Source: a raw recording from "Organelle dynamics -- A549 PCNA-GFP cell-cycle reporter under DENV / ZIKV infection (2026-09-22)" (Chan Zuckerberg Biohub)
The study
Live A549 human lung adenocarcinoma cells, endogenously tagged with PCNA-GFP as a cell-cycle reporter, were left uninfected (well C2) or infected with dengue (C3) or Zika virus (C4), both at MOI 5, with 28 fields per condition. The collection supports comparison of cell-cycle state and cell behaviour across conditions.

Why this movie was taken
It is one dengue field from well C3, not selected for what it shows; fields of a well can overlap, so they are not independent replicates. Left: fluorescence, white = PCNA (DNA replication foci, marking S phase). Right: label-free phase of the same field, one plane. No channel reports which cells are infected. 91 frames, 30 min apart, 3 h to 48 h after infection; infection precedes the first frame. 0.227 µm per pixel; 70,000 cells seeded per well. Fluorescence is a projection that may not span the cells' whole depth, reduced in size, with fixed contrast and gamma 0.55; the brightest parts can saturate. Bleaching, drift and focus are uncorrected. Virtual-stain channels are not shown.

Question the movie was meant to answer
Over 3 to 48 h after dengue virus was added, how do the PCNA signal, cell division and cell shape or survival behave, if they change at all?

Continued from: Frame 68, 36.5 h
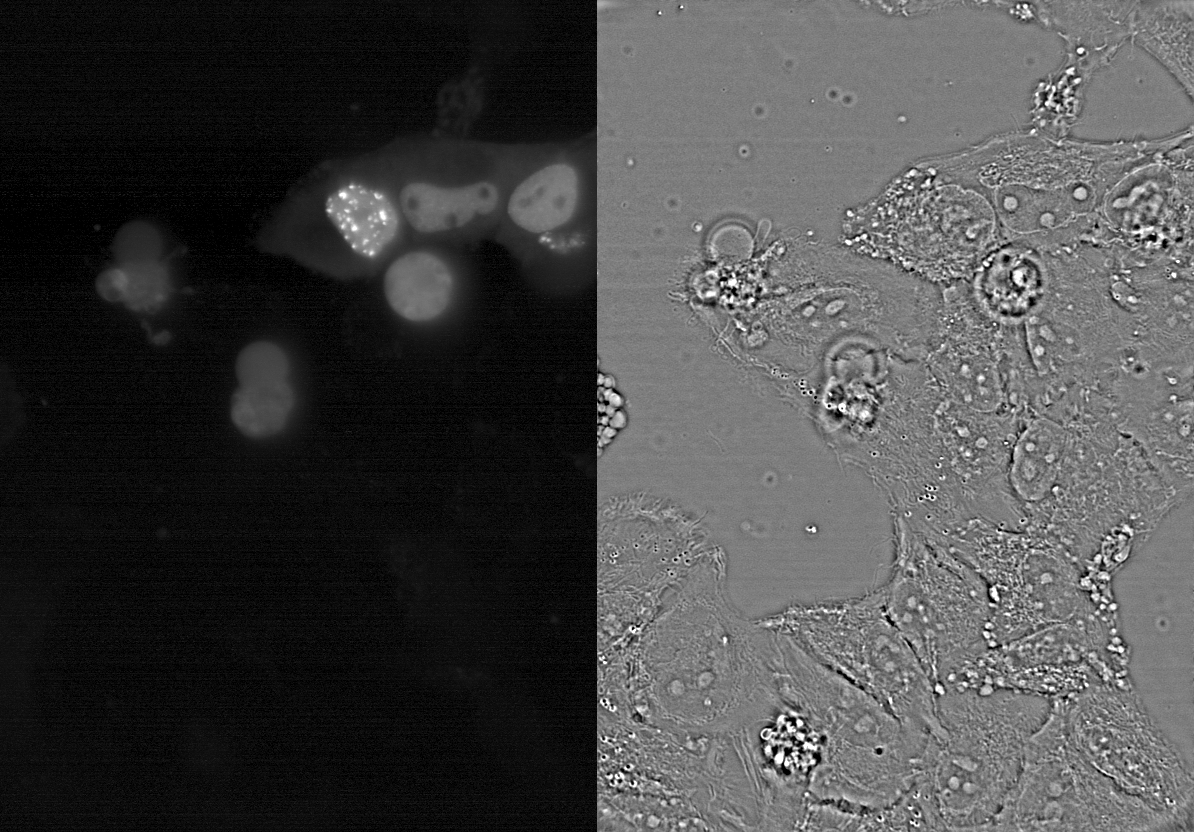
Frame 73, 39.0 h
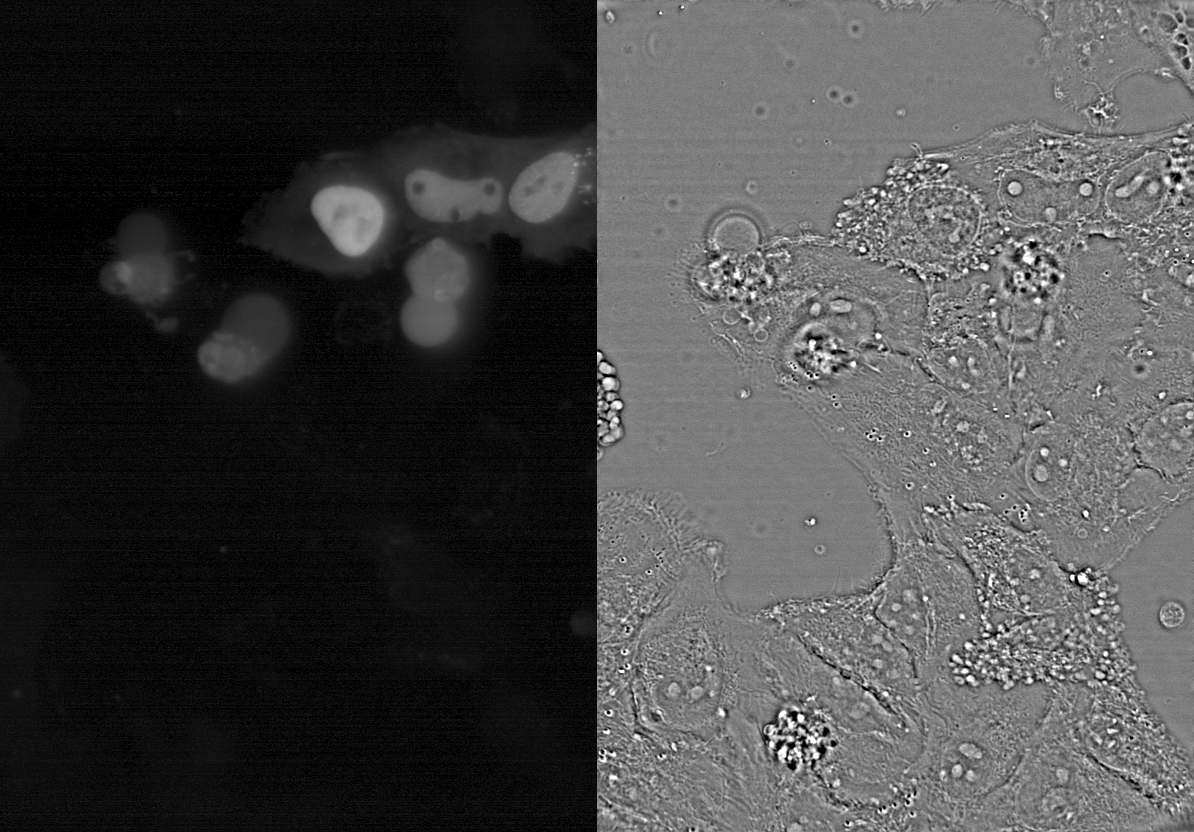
The left older daughter finishes replicating its DNA and enters G2. Its large late-S foci are still bright at 36.5 h but gone by 37.0 h, leaving strong, even nuclear PCNA around nucleoli, as expected when the last heterochromatic forks finish and clamps unload. S phase took about 18 to 19 h, long but apparently completed. At 39.0 h it has been in G2 for about 2 h with no rounding, so delay is not yet established.

The third daughter, the right-hand nucleus, has now been without clear foci for about 4 h. That is longer than the 1 to 2 h G2 of earlier cells, but an uninfected cell here waits 6 to 7 h, so a G2 delay or stalled exit from S is not established. The fourth, bent nucleus is diffuse again. Bright puncta beside the third nucleus shift around and across it; they descend from the first dead cell's fragments next to it, so they are probably debris or vesicles, not replication foci.

The lower dead daughter's sphere deforms at 37.5 h and swells out a balloon by 38.5 h, repeating its neighbours' probable secondary necrosis. An unlabelled cell near the lower right becomes more heavily blebbed, possibly from stress.

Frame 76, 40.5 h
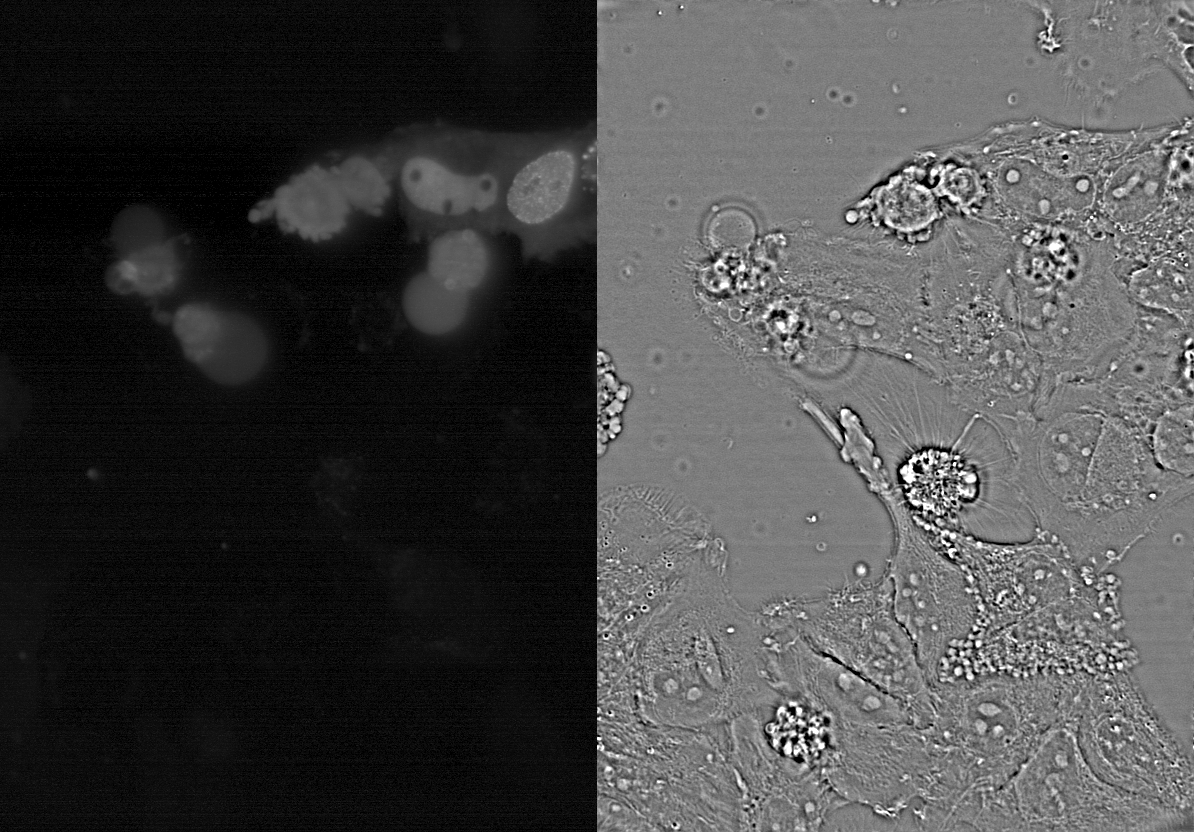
The left older daughter completes G2 and enters mitosis, then probably divides. Its nuclear PCNA is still concentrated but mottled at 39.5 h, fitting prophase chromatin condensation. By 40.0 h the cell is a smooth sphere on retraction fibres with PCNA throughout, so its nuclear envelope has broken down. By 40.5 h it is two adjoining, blebbed bodies. G2 therefore lasted only about 2.5 to 3 h, with no prolonged checkpoint arrest despite the long S phase. The bodies look unequal and ragged, so uneven cytokinesis or death at mitotic exit is not excluded, though earlier daughters also blebbed.

The third daughter, the right-hand nucleus, regains PCNA foci without dividing. Faint puncta appear at 39.5 h and by 40.5 h fill its interior and rim, about 4.5 h after its first S-phase foci vanished. Its clamps are loading again, as in an interrupted S phase that resumes, repair, or re-replication; PCNA alone cannot tell which. The bent fourth nucleus beside it stays diffuse.

Below, an unlabelled spread cell contracts by 39.5 h into a blebbing, granular ball that has not respread, more like apoptosis than mitosis.

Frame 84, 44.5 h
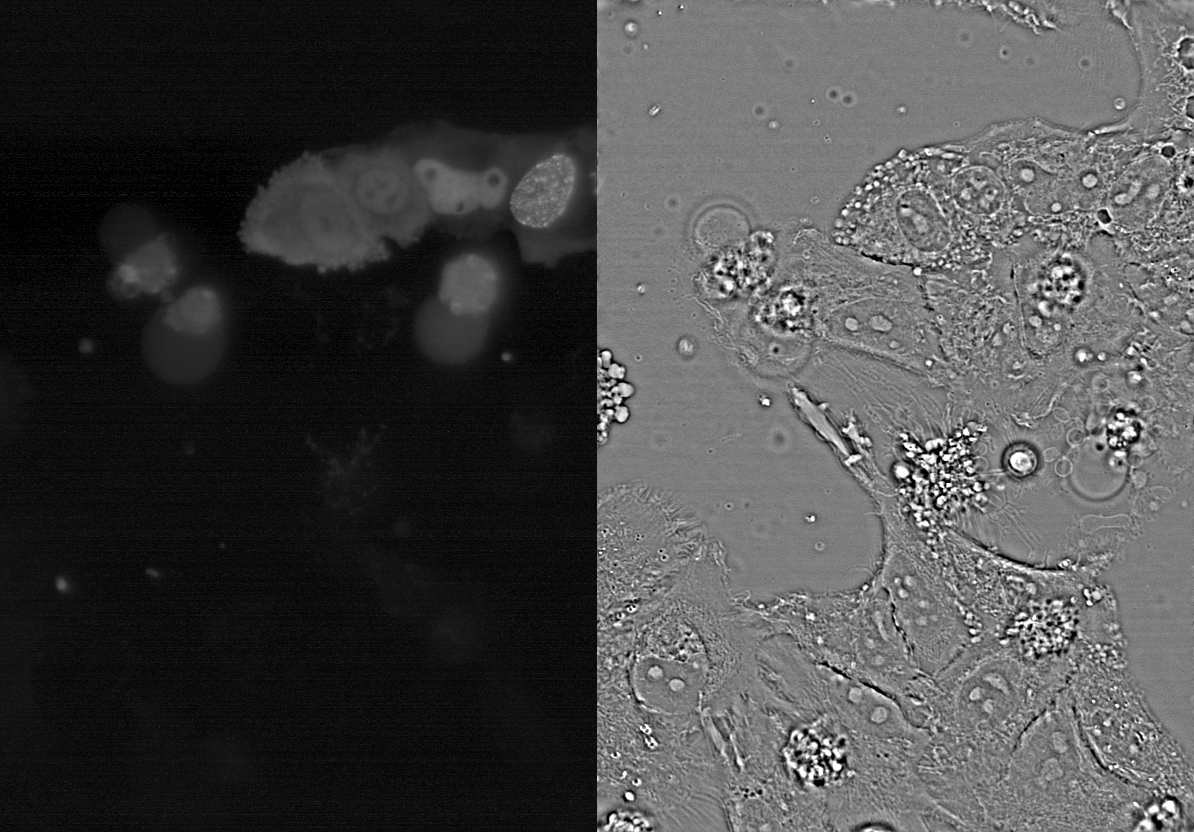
The cell that divided at 40.5 h exits mitosis successfully: its unequal daughters flatten by 41.0 h and rebuild nuclei with nucleoli, so death at exit is now unlikely. Four hours on, nuclear PCNA is barely above the cytoplasmic level in either daughter, whereas uninfected daughters here reach roughly two- to fivefold in that time, and their edges still bleb. This suggests unusually incomplete nuclear import or respreading, though few cells can be compared.

The third daughter's returned foci last at least 5 h and become brighter and more distinct by 44.5 h, so clamp loading is sustained rather than a flicker. This supports resumed or repeated DNA synthesis, although extensive repair is still possible. The bent fourth nucleus stays diffuse about 35 h after its birth, favouring prolonged G1 or arrest.

Death spreads among unlabelled cells. A broad cell at the right contracts and blebs violently by 42.0 h, then swells a clear balloon by 44.5 h, probably secondary necrosis. The heavily blebbed cell below contracts into a granular mass by 44.0 h, and the cell that contracted at 39.5 h stays a ragged, branched remnant, supporting apoptosis. Late dengue stress could contribute, but infection remains unmarked.

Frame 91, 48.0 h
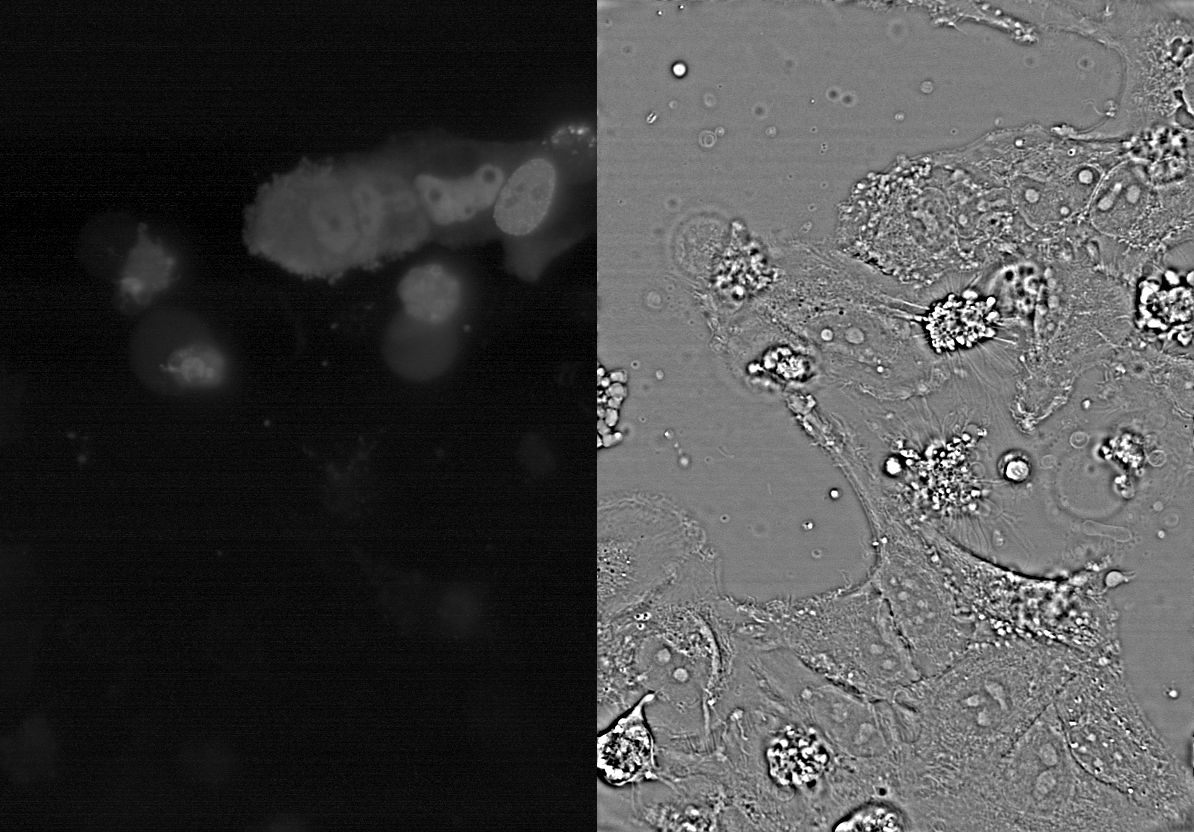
Death continues among cells with little PCNA signal, while the surviving tagged cells stay attached. A cell at the upper right edge contracts by 46.0 h around bright puncta, probably vesicles or debris rather than replication foci. Another shrinks by 47.5 h into a blebbing ball on retraction strands beside the dead lower daughter, and others collapse at the right and lower left. Apoptosis is likely, although the latest could still be reversible. The cell that contracted into a granular mass at 44.0 h now looks flatter, so its death is not certain.

The third daughter's foci grow finer and weaker over diffuse PCNA after 45 h and are faint by 48.0 h, without coarse late-S clusters or mitosis, so its second round of clamp loading is subsiding as the first did. The bent fourth nucleus remains diffuse 39 h after its birth, supporting prolonged G1 or arrest. The newest daughters' nuclei distort and stay poorly enriched in PCNA.

Over 48 h, replication and division persist while deaths accumulate after 23 h. Late dengue stress is plausible, but this unmarked field alone cannot establish it.

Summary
PCNA clamps gather at replication forks, so their foci mark S phase. Two tagged cells already replicating at 3 h pass through late S and a short G2, then divide by 9.0 h. A third replicates from 4 to 19 h and divides at 22.5 h. Of the four older daughters, two start S phase by 18-19 h and a third at 22.5 h. The left one replicates for 18-19 h and divides at 40.5 h. The lower one loses its foci by 28 h without a coarse late-S stage, then dies. The third loses its foci by 35.0 h, also without that stage, and regains them from 39.5 h. The bent fourth shows no ordinary S phase in 39 h, only sparse PCNA puncta from about 29 to 35 h.

Death begins at 23.5 h in the non-replicating flanking cell. Both daughters born at 22.5 h and the lower older daughter follow by 33 h. These cells contract, bleb and later balloon, suggesting apoptosis followed by secondary necrosis. Poorly labelled cells also collapse, especially after 39 h.

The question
The movie answers this partly. PCNA foci form and dissolve throughout, and division continues at 9.0, 22.5 and 40.5 h, so there is no uniform block to replication or division. Long timings alone are not a viral sign: uninfected cells in the same experiment include an S phase of at least 17 h, a G2 of 6 to 7 h and nuclei that long stay diffuse. Survival is what differs most. In three uninfected fields cells keep dividing, lose few neighbours and fill 94 to 100% of the area by 48 h. This field and two others from the dengue well collect contracted, ballooned bodies from the 20s of hours on, and this one reaches only about 70% cover. That supports late dengue-associated death. It does not show which cells are infected: each condition is one well, starting densities differ, fields may overlap, and several tagged cells here are related. Infection staining and independent wells are needed.

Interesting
1. The third daughter loses its foci by 35.0 h and regains them for about 8 h from 39.5 h without mitosis. The identity is secure, because the nucleus can be followed frame by frame; the mechanism is not. Interrupted replication, repair or re-replication would all fit. The lower daughter's faint puncta before death, the fourth's sparse puncta and two brief lapses in the left daughter hint that clamp loading is unstable in several relatives. EdU pulses, DNA content and γH2AX, in infected and uninfected cells, would test this.

2. Daughters keep much PCNA cytoplasmic and bleb for hours after mitosis. Uninfected daughters do this too, but four hours after division their nuclei hold roughly two to five times the cytoplasmic level, against one to two times here. The comparison rests on a few cells. Dengue lowers several nuclear-pore proteins by 24 h in other work (PMC7354628), so slower import is plausible late, but it would not easily explain the daughters born at 9 h; poor respreading could. An import reporter and nucleoporin staining would help.

3. Sisters born at 22.5 h die about 6 and 9 h later, suggesting inherited damage or shared infection. The deaths are clear; linkage is a weak inference from one pair. Lineage tracking across fields with a caspase reporter, viral staining and reduced light exposure could separate these explanations.

